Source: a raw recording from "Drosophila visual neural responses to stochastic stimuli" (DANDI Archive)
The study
The authors image neurons of the motion-detection circuit in the optic lobe of living fruit flies shown visual stimuli. They alter ion channel expression in single cell types to ask how input timing bears on the speed tuning of the direction-selective T4 and T5 cells.

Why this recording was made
It is one of a set of Mi1 recordings from control and manipulated flies. Mi1 gives excitatory input to T4. This female fly carries a dominant-negative eag potassium channel in Mi1. One two-photon panel (930 nm excitation) shows GCaMP6f in Mi1, brighter when calcium rises. The clip covers raw frames 1-780 of 10105, four averaged per frame (about 0.31 s each), 0 to 59.69 s, assuming 13 Hz (a series header says 3 Hz, taken to be an error). What was shown during the clip is not stored. Stripes or uniform flicker are probably stray stimulus light. Frames appear already motion-corrected, so black margins and jumps can occur; 12 raw frames with large shifts were moved back. Contrast is fixed within this movie but set separately for each movie; 1 px smoothing, gamma 0.9, enlarged 2x. No scale; orientation may be rotated or mirrored. The clip was not chosen for its content and may be uneventful.

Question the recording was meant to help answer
How does calcium in Mi1 neurons vary over time during visual stimulation when this potassium channel is disrupted, compared with control flies?

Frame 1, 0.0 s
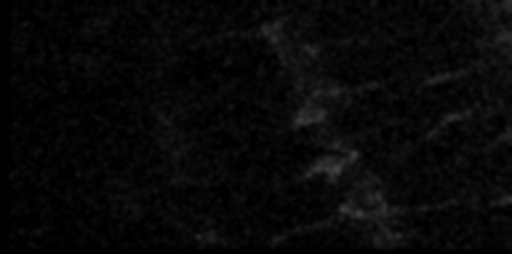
Mi1 neurons carry the brightness-increment (ON) signal through the medulla. From other work, each visual column has one Mi1, whose neurite crosses the layers and arborizes mainly in M1, M5 and M9-10. Light reduces glutamate release from L1, which relieves GluClα inhibition, with GABA receptors also contributing (PMC6845231), so Mi1 depolarizes, calcium enters and acetylcholine is released onto T4 dendrites in M10. Mi1 signals mostly with graded voltage, so the potassium currents that repolarize it should help set how long each response lasts. Here dominant-negative Eag should weaken one of those currents, and the recording asks whether calcium transients become larger, slower or otherwise altered. Without a control fly alongside, this clip alone cannot show that.

At this moment GCaMP6f reports low calcium throughout the labelled cells. The clearest signal lies in a slanting row of separate patches, probably neighbouring columns' arbors within one medulla layer. Thin, roughly parallel processes on one side fit the neurites linking layers, and a much fainter band on the other side may be a second arbor layer. I can't assign M1, M5 or M9-10 confidently from this view. The patches differ modestly in brightness, which could reflect indicator expression or how the optical plane cuts each arbor as easily as activity. This frame serves as a provisional baseline.

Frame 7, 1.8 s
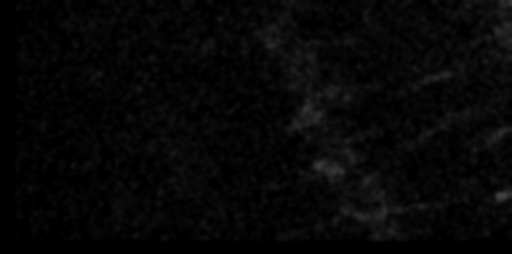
Mi1 calcium stays low, with no sustained rise spreading along the row of arbors or confined to one column. Each arbor's bright spots change shape and strength from one sample to the next. The neurites fade in and out in segments too, and these changes come with shifts of the whole tissue, so brain movement through a thin optical plane and low photon counts explain them better than calcium signals in individual branches. The slightly dimmer arbors at 1.8 s fall within that same flicker.

The intervening samples do support the columnar reading: near the lower end of the row, one thin process enters an arbor from one side and appears to continue out the other, as expected of an Mi1 neurite that branches in one layer and runs on to the next.

The quiet could mean no strong ON input reached these columns, but the stimulus is unknown. It also shows that disrupting Eag does not leave GCaMP conspicuously bright or produce large spontaneous transients in these two seconds; subtler effects remain open.

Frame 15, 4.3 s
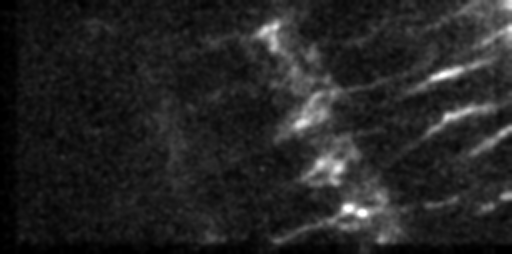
Mi1 neurons stay quiet until about 3.4 s. GCaMP signal then climbs at 4.0 s and jumps at 4.3 s in every visible arbor and neurite together. One reading is a shared ON response: a wide-field brightening would relieve L1 inhibition in all columns at once, and GCaMP6f can rise this fast. But the tissue without obvious labelling also brightens and turns grainier, which Mi1 calcium cannot explain. Stray light from such a flash could add background, yet a change in laser power or detector gain would lift everything too, and the brain also shifts around this time. I can't yet call this a calcium transient, nor credit it to weakened Eag; a decay in the cells would favour calcium, while a lasting step would favour the microscope.

The stronger signal does clarify anatomy. Thin processes leave the lowest and uppermost arbors toward the faint band, now clearer, supporting a second arbor layer on the same neurites.

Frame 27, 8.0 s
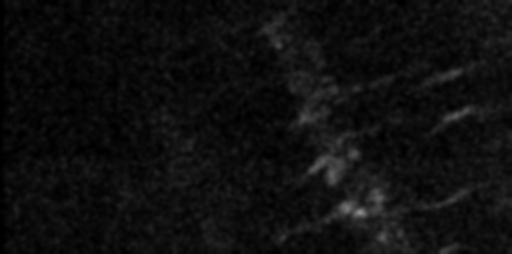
Mi1 neurons now appear to have had a brief calcium transient. GCaMP signal falls steeply in every arbor and neurite within about 0.6 s of the 4.3 s peak, is weak by 5.5 s and stays low through 7.4 s. The unlabelled tissue follows a different course: its haze persists at 4.9 and 5.5 s and clears only by 6.2 s. A single change in laser power or gain should have moved both together. If the haze is stray stimulus light, Mi1 probably responded to light onset and relaxed while the light was still on. The brain also shifts after 4.3 s, changing which neurites are in the plane, so lost focus may exaggerate the drop.

Such a fast fall fits GCaMP6f kinetics and suggests that other conductances can still repolarize Mi1 with Eag weakened; whether it is slowed needs controls.

At 8.0 s the arbors brighten modestly, with a slight rise in background. This could be another response starting, but one sample can't settle it.

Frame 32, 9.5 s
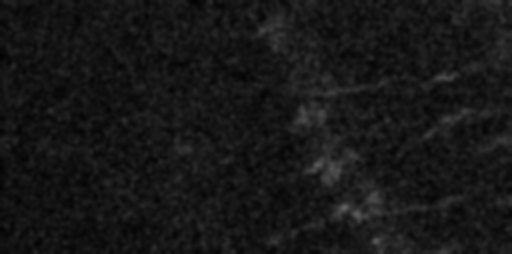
Mi1 neurons fire off a second shared calcium transient, so the slight brightening at 8.0 s was its start. GCaMP signal peaks at 8.3 s in every visible arbor, the neurites and the faint second band, stays strong at 8.6 s, drops sharply by 8.9 s and is near baseline at 9.5 s. The same arbors stay recognizable throughout, so lost focus cannot explain this decay, which strengthens the calcium reading of the first event too.

The background haze again outlasts the cells' signal and is still close to its full level at 9.5 s. If that is stimulus light, Mi1 responds to the brightening and then relaxes while nearly all the light persists. In otherwise unmanipulated flies, Mi1 calcium also peaks at light-on and decays to a plateau within 2 s (PMC6845231), and GABAergic C2 feedback sharpens it (PMC13211874). Relaxation during light is therefore normal for this cell; here it could come from L1 adaptation, inhibition and remaining potassium currents.

The peaks lie about 4 s apart, hinting at a repeating full-field stimulus, though two events cannot establish a period. Recovery within about a second shows that weakening Eag does not lock Mi1 into prolonged calcium elevation; GCaMP kinetics and the lack of controls hide smaller slowing.

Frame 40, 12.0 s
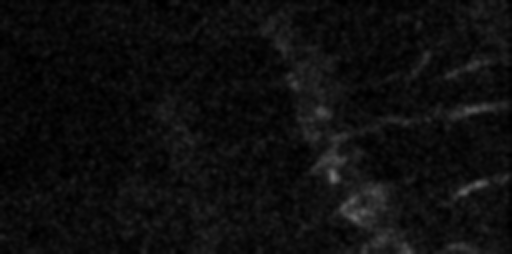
Mi1 neurons stay at low calcium for most of this interval, then may be starting a third response. The background haze is still present at 9.8 s and gone by 10.5 s, much as it vanished between 5.5 and 6.2 s after the first event. If it is stray stimulus light, each bright phase lasts about 2 s and a similar dark phase follows. No obvious GCaMP transient accompanies the haze's disappearance, as expected of an ON cell, in which restored L1 glutamate release should inhibit Mi1.

At 12.0 s several arbors and neurites brighten modestly and the background lifts slightly. This resembles 8.0 s and comes 4 s later, so a repeating full-field stimulus becomes more plausible, though one weak sample does not establish a response.

Tissue shifts bring other neurites into the plane, including one reaching a middle arbor, so their appearance is not activation. With Eag weakened, Mi1 still shows no conspicuous spontaneous calcium between events.

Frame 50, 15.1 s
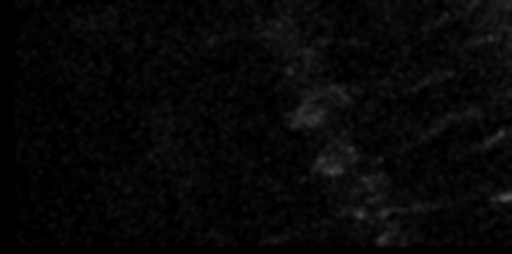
Mi1 neurons complete a third shared calcium transient, so the faint brightening at 12.0 s was its onset. GCaMP signal is strong at 12.6 s in every visible arbor, the neurites and the faint second band, and mostly gone by 13.5 s. Three rises about 4 s apart now make a repeating full-field stimulus the best explanation, with all columns driven together through L1 disinhibition. The haze again outlasts the cells' signal, weakening by 14.2 s and gone by 14.5 s with no new Mi1 rise, which fits a transient ON response followed by light-off.

At 12.9 s the arbors have dimmed while some neurites remain very bright. That could mean calcium clears more slowly in the neurites, but the brain shifted just then and different segments entered the plane, so I wouldn't compare compartments or measure decay here. Mi1 still returns to low calcium between responses with Eag weakened, though any modest prolongation needs controls.

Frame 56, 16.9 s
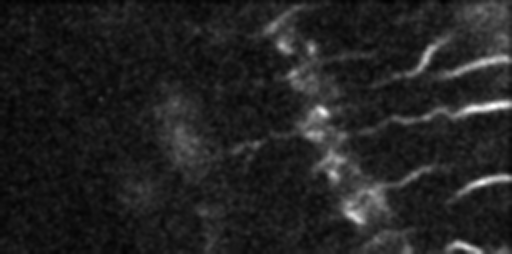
Mi1 neurons give a fourth shared calcium transient, about 4 s after the third, so a repeating full-field stimulus is now well supported. GCaMP signal lifts slightly at 16.0 s, surges by 16.3 s in all visible columns, stays high at 16.6 s and is falling at 16.9 s while the background haze persists. Quiet arbors beforehand again argue against continuous spontaneous firing with Eag weakened.

The same arbors and neurites stay recognizable from 16.3 to 16.9 s, so compartments can be compared more safely than at 12.9 s. Arbors dim conspicuously while the thicker neurites remain bright, suggesting slower calcium clearance in the neurites. A thicker process has less membrane per volume for extrusion, which could explain this, but clipped bright pixels and small focus changes could also exaggerate it, and nothing here ties it to Eag.

One process enters a middle arbor and another continues toward the second band, which also brightens, consistent with a linked arbor layer.

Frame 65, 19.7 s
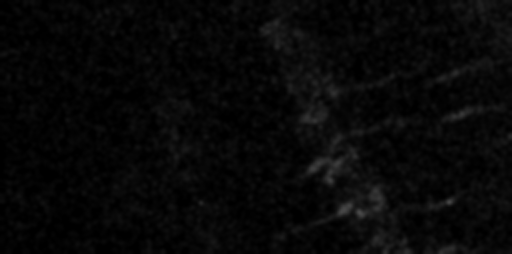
Mi1 neurons finish their fourth transient and return to rest. GCaMP signal in the neurites, which had outlasted the arbors at 16.9 s, drops sharply by 17.2 s and is weak by 17.8 s. Any extra calcium in the neurites therefore lasts only about one sample longer, a small lag that thicker processes or clipped peak brightness could explain without Eag.

The background haze persists at 17.8 s and is gone by 18.5 s, again with no Mi1 rise. This repeats the pattern of a brief response to light-on and none to light-off. Because the haze adds to the arbors too, I can't tell whether Mi1 holds a small calcium plateau during light, or dips below rest in the dark.

Through 19.7 s the columns stay quiet. The process leaving the lowest arbor toward the second band probably drifted into the plane. If the rhythm holds, another response should begin soon.

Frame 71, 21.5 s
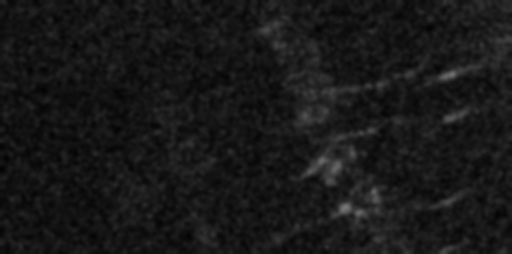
Mi1 neurons produce a fifth shared calcium transient, again about 4 s after the last, as expected if the same full-field light step keeps relieving L1 inhibition in every column. GCaMP signal lifts faintly at 20.0 s, surges at 20.3 s, peaks at 20.6 s, is falling by 20.9 s and is only slightly above rest at 21.5 s, while the background haze persists. The response size shows no obvious run-down across cycles, so Mi1 and its inputs recover within each dark phase.

The thin neurite entering a middle arbor brightens until 20.6 s and stays bright at 20.9 s, when the arbors have already dimmed. It is neither thick nor strongly clipped, so those explanations for the neurite lag now look weaker; spread of voltage or calcium from the arbor, or slower local clearance, could contribute, though small focus shifts remain possible.

The second band rises too, along with a faint patch beyond it, perhaps a deeper arbor. Recovery within about a second is still no measure of Eag's effect without controls.

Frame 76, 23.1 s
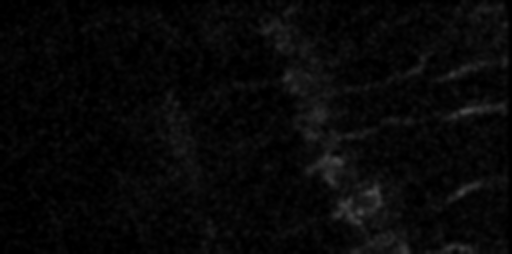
Mi1 neurons settle back to resting calcium and pass through the end of the fifth light phase without an OFF response. The background haze is still present at 21.8 s, partly reduced at 22.2 s and gone by 22.5 s, about 2 s after the transient began, as in earlier cycles. The lower arbors dim along with the surrounding tissue but stand out from it about as much after the haze clears as just before. Most of that dimming is therefore probably lost stray light, which argues against a large calcium plateau late in the light phase or a deep dip at light-off. Smaller ones could be hidden, especially because GCaMP6f reports falls below a low resting level poorly.

The more continuous neurites at 22.5-23.1 s, and the thin process extending from an upper arbor toward the second band, probably reflect small tissue drift. With Eag weakened, Mi1 shows no conspicuous rebound or spontaneous calcium in the first second of darkness.

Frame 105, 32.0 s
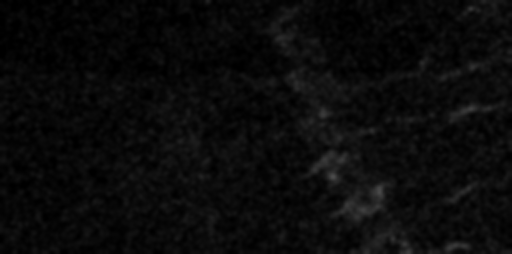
Mi1 neurons complete two more shared calcium transients and return to rest, just as the next light phase seems to begin. GCaMP signal climbs in all visible columns at 24.3 s, is strong at 24.6 s and near rest by 25.5 s while the haze persists. It is low again at 28.0 s, intense by 28.6 s, falling at 28.9 s and near rest by 29.5 s. The 4 s rhythm therefore continues without a missed cycle or obvious run-down. Neurite lag is mixed here: the neurite of the lowest arbor dims with its arbor by 28.9 s while others stay bright, so a general clearance difference looks less certain.

At 32.0 s the tissue background has risen below a horizontal boundary but not above it, while the arbors have hardly brightened. Stray light switching on partway through the scan would explain this, supporting stimulus light as the haze's source. The light has then been on for only about 0.05 s of this sample, too briefly for L1 disinhibition and the indicator to produce a visible rise. Earlier samples with about 0.1 s of light already showed the lower arbors brightening, so the calcium rise probably starts within roughly 0.1 s of light. That latency, like the recovery, says nothing about Eag without controls.

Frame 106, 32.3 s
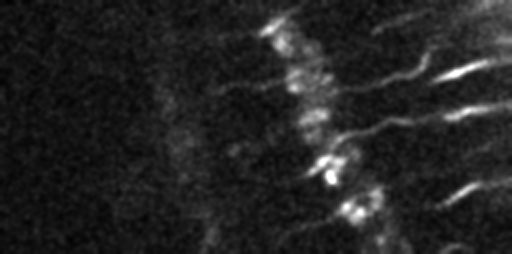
Mi1 neurons respond to the new light phase: within one sample, GCaMP signal surges in every visible arbor, the neurites and the second band. This keeps the 4 s rhythm and confirms that the partial haze at 32.0 s marked light onset, since the background is now raised above the boundary as well as below it. Because each sample averages four raw frames, darkness above that boundary suggests the light came on during the last of them, so Mi1 calcium probably rises strongly within roughly 0.3 s. L1 disinhibition, calcium entry and indicator binding all fit within that time.

Arbors and neurites rise in the same sample, so any compartment difference lies mainly in the decay. The response also links the anatomy: a neurite joins the brightest arbor, and thin processes leave an upper and a lower arbor toward the second band, as expected of Mi1 neurites crossing layers. The intense spots within arbors may be calcium-rich varicosities, though focus and expression also matter. Eag's effect on this rise remains unknown without controls.

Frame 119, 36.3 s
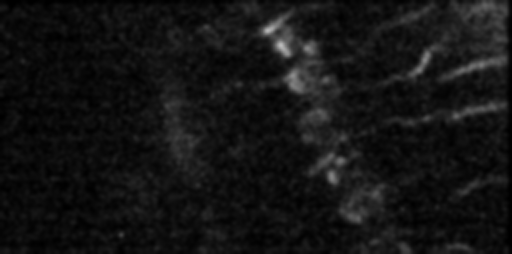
Mi1 neurons complete the response that began at 32.3 s, rest, and start another. GCaMP signal peaks at 32.6 s. At 32.9 s it is already fading in the upper arbors but persists along thin neurites, including the one joining the brightest arbor, which itself stays intense. That revives the idea of a neurite lag without settling its cause: current or calcium could spread from the arbors, or clear more slowly in the neurites, and the plane may have shifted. By 33.5 s both compartments are weak, so the lag is brief.

The background haze remains at 33.5 s and is gone by 34.5 s; the columns then stay quiet through 36.0 s, again without an OFF response or obvious spontaneous activity.

At 36.3 s, arbors, neurites and the second band brighten together, four seconds after the last rise, as light returns. This time the haze reaches only about 40% of its earlier level, so the light is probably dimmer. The upper arbors respond strongly while the lower ones barely rise. A dimmer step, an early sample of the rise or a slightly different plane could each explain that, so it doesn't show run-down. Controls are still needed to see whether weakened Eag changes this decay.

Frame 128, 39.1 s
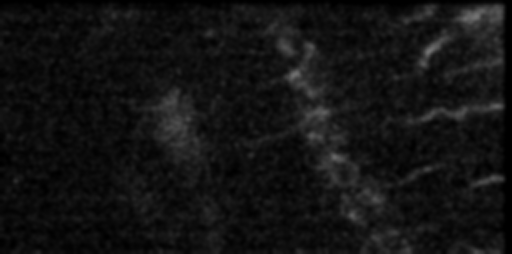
Mi1 neurons complete the transient that was starting at 36.3 s, but this time the light does not go off. GCaMP signal is strong by 36.6-36.9 s in every visible arbor, the neurites, the second band and a patch beyond it. The lower arbors, weak at 36.3 s, now brighten clearly, so that sample probably caught the rise early rather than showing run-down.

The fall is uneven: upper arbors fade by 37.2 s, while the thicker neurites and one lower-middle arbor stay bright through 37.5 s. The lag is therefore not simply neurite versus arbor; columns may clear calcium differently, or sit differently in the plane. Signal is still moderate at 38.2 s, about 2 s after onset, when earlier flashes had left almost none, and remains a little above rest at 39.1 s. The background haze holds at roughly half its earlier level throughout, instead of vanishing after 2 s. Mi1 is therefore probably relaxing slowly under dimmer, sustained light, perhaps toward the plateau that Mi1 shows during long light steps in other flies (PMC6845231). The changed light and plane could both contribute, so Eag cannot be singled out from one cycle.

At 39.1 s the second band remains more visible than at 36.3 s although the arbors are dim, probably because the tissue shifted rather than because calcium persists there.

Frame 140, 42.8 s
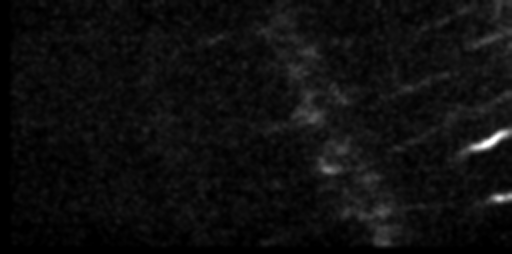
Mi1 neurons do not give the shared transient expected near 40.3 s, and the light shows why: the background haze has stayed on at about half its flash level, with no dark phase and no new step. The four-second flashes have been replaced by dimmer, continuing light, to which Mi1 has largely adapted.

GCaMP signal then rises unevenly. A lower-middle arbor strengthens at 40.6-40.9 s while the light still looks steady, so a plane shift or an input the haze doesn't report may explain it. At 41.2-42.2 s the next arbor below brightens severalfold and the upper arbors gain less. The haze changes character at the same time, losing its fine stripes and beginning to fluctuate. It is high at 41.8-42.2 s and lower by 42.5-42.8 s, when the arbors dim too. A fluctuating stimulus is therefore probably driving Mi1, some columns more than others. The second band is almost lost by 42.2 s, so a change in depth could also bring different arbors into focus.

Two thick neurites become intense by 42.2 s and remain so as the arbors fade. Calcium may linger there, but their sudden appearance during this shift makes newly exposed neurites at least as likely. At 42.2 s one process crosses a lower arbor, supporting the through-going Mi1 neurite. None of this isolates an Eag effect.

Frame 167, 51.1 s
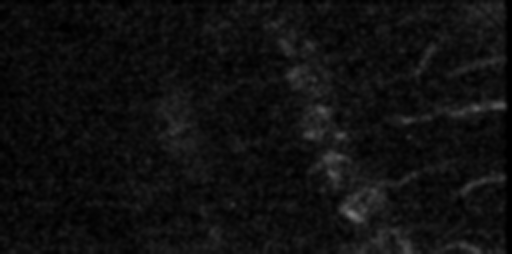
Mi1 neurons give further uneven calcium rises while the light fluctuates, then settle to rest once it steadies. GCaMP signal climbs at 43.7 s in the middle and lower-middle arbors, and at 44.9 s more evenly in all arbors and several neurites, both when the haze is bright. The intense pair of neurites fades by about 44 s as the plane shifts. From about 46.2 s the haze becomes steady and finely striped again, and by 46.5-48.6 s the arbors sit close to the level they had in darkness. Light alone therefore doesn't hold Mi1 calcium conspicuously high; changes in light drive it, as expected of a cell that signals contrast.

No response appears at 48.0 or 48.6 s, when the old rhythm would predict one, because the light no longer steps. At 48.6 s two neurites reappear close to where the intense pair lay at 42.8 s, but far dimmer. This tilts the earlier brightness toward a real calcium rise in those neurites, rather than exposure alone, though depth may still differ.

From 50.2 s the lower arbors brighten modestly and the second band returns. Different neurites also come into view, so a plane shift probably explains much of this, and a small calcium rise cannot be excluded. Weakened Eag produces no conspicuous sustained or spontaneous shared activity in this steady light.

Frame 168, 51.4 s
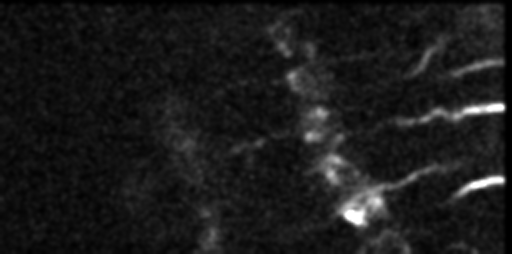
Mi1 neurons show an abrupt but uneven calcium rise as the light changes. Within one sample, GCaMP signal jumps about four- to sixfold in two thick neurites and the lower arbor, while the upper arbors only about double. The main neurites keep nearly the same paths as at 51.1 s, so exposure by a plane shift cannot easily explain the jump. This strengthens the case that the similar pair near 42 s also carried real calcium. The second band does change shape and a process leading toward it appears, so some drift contributes.

The tissue haze brightens by about half in the same sample and loses its fine stripes, as it did when the light began to fluctuate near 41 s. A new fluctuating phase has probably begun with a brightening, which would disinhibit Mi1 through the ON pathway. The earlier flashes raised upper and lower arbors alike, so the unevenness suggests that this stimulus differs across the visual field, or that columns differ in sensitivity to a smaller step. The brightest neurites may belong to columns whose arbors lie outside the plane. Spontaneous depolarization is less likely given the coincident light, and nothing here ties the response to weakened Eag.

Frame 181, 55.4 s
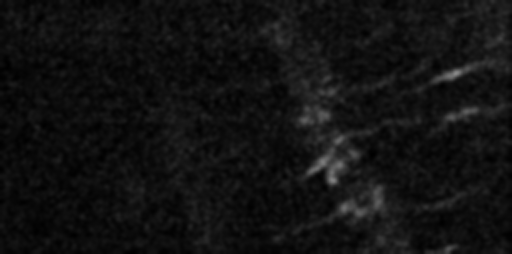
Mi1 neurons end the uneven calcium rise quickly, then give at least two smaller ones. By 52.0 s GCaMP signal has fallen severalfold in the lower arbor and both thick neurites, which keep the same paths, so calcium decay explains the drop better than lost focus. The light falls too: the haze at 52.0 s is close to its dark level. The same structures strengthen again at 52.6-52.9 s and weaken by 53.2-53.5 s. At 53.8 s the two lower arbors brighten once more, with other neurites now in the plane.

The haze is bright at 51.4, at 52.6 and again around 53.8 s, with dips between, so the three rises about 1.2 s apart are probably ON responses to fluctuating light rather than spontaneous depolarization. Their unequal strength between columns remains unexplained; the haze pools light from the whole display and cannot show a spatial pattern.

From 53.8 s the plane shifts, exposing a neurite that enters a lower-middle arbor and another leaving the arbor below, so later dimming cannot be read as decay alone. The rapid fall when the light dims again shows no prolonged calcium elevation with Eag weakened, but controls are needed to detect modest slowing.

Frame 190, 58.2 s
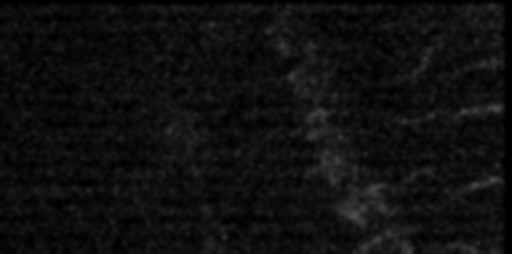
Mi1 neurons settle to low calcium as the fluctuating light gives way to steady light. GCaMP signal in the lower-middle arbor, the arbor below and their neurites is still raised at 55.4-56.0 s, drops between 56.0 and 56.6 s, and is at rest by 57.2 s. The tissue is also moving: the neurite entering the lower-middle arbor disappears while another comes into view beside the arbor below. Lost focus therefore contributes to how branches vanish, but the arbors all decline together, so real calcium decay is likely as well.

The haze dips at 55.7 s and at 56.0 s is raised above and below a darker strip, as expected if the light changes during the scan. From 56.3 s it is even and finely striped, as in the steady phase before 51 s. The brightening at 56.0 s leaves Mi1 about where it was, perhaps because the light is too brief or aimed at other columns. Once the light is steady, the arbors return to the level they had in darkness, which again fits a cell driven by changes in brightness. With Eag weakened, Mi1 shows no conspicuous spontaneous activity here.

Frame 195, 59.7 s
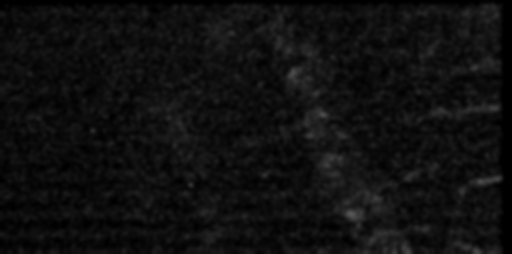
Mi1 neurons stay near resting calcium as the clip ends, with no shared rise and no column clearly separating from its neighbours. A thin neurite becomes traceable into the large lower arbor by 58.8 s, is clearest at 59.1-59.4 s, then breaks up by 59.7 s. Its arbor does not brighten with it, so a small depth shift explains this better than calcium entering that branch. A spot on the arbor's lower edge stays the brightest point throughout, probably a varicosity holding more indicator or resting calcium. The second band's flicker stays within noise.

The background is still raised to roughly half its flash level and finely striped, so steady light probably continues. Mi1 rests in it at about the level it held in darkness.

Across the minute, Mi1 with weakened Eag gave brief, repeatable responses to probable full-field light-on, a slower-fading response when dimmer light came on and stayed, then smaller, uneven ones mainly while that light fluctuated, and recovered each time. Whether those responses are larger or longer than normal needs control flies and the stimulus record.

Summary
Mi1 neurons relay brightness increments. From other work, light reduces glutamate release from L1, which relieves GluClα inhibition, with GABA receptors contributing (PMC6845231), so Mi1 depolarizes, calcium enters and acetylcholine reaches T4. Here Mi1 rested at low calcium until about 3.7 s. Background haze, probably stray stimulus light, then switched on eight times, 4 s apart from 4.2 to 32.3 s, for 2 s each. All visible columns gave a brief shared GCaMP transient at each onset. Calcium fell while the haze persisted and did not rise when it ended, which suggests transient ON responses to full-field light.

At about 36.2 s the light returned at roughly half strength and stayed on. Mi1 peaked at 36.6-36.9 s, less uniformly and with a longer tail. The light then alternated between steady phases and fluctuating ones (about 41.3-46.2 and 51.3-56.3 s). Uneven Mi1 rises fell mainly in the fluctuating phases, near 41-42, 43.7, 44.9, 51.4, 52.6-52.9 and 53.8 s; one smaller rise at 40.6 s came just before. In steady light calcium settled close to its level in darkness. Neurites and arbors often rose together, while tissue drift repeatedly changed which branches were visible.

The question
This movie answers the question partly. It describes calcium in Mi1 with weakened Eag: low between events, beginning to rise within roughly 0.1 s of light, and returning near rest within roughly a second during the 2 s flashes. Any plateau late in a flash is only a few percent of the peak. The regular responses show no obvious run-down, although clipped peaks hide modest amplitude changes. Under fluctuating light, Mi1 follows brightening at about one-second intervals. Weakened Eag therefore does not lock Mi1 into prolonged calcium elevation here. The clip cannot show whether responses are larger, slower or more variable than in control flies. It has no stimulus record, the two control clips examined from the same dataset show no such flashes, and 0.31 s samples plus GCaMP6f kinetics blur fast differences.

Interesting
First, some neurites outlast the upper arbors. About 0.6-0.7 s after several light onsets, thin, unclipped neurites kept about half to nearly nine-tenths of their rise, upper arbors about a third to six-tenths; the lowest neurite showed no lag. Calcium may clear more slowly there, or current may spread from the arbors. Confidence is low to moderate, because one middle arbor also lagged and drift contributes. Fast volumetric imaging with a static red marker, plus voltage imaging, would test this.

Second, calcium falls while the probable light persists, and little plateau remains. In other flies Mi1 also decays within 2 s, but to a plateau (PMC6845231), and C2 feedback sharpens it (PMC13211874). Adaptation in L1, circuit inhibition or remaining potassium currents could produce this; the small plateau may reflect the stimulus or layer rather than Eag. I am fairly confident of the transient shape, but not its cause. Recorded light steps with paired L1 glutamate and Mi1 voltage imaging, in control and dominant-negative flies, would separate these.

Third, at 51.4 s, as the light brightened, some neurites and a lower arbor rose four- to sixfold while the upper arbors doubled, although full flashes drove all of them strongly. A spatially patterned stimulus is likely; column-specific sensitivity is possible, and spontaneous depolarization less so. Confidence is moderate in the unevenness and low in its cause. Receptive-field mapping, repeated identical stimuli and recordings in darkness would distinguish them.

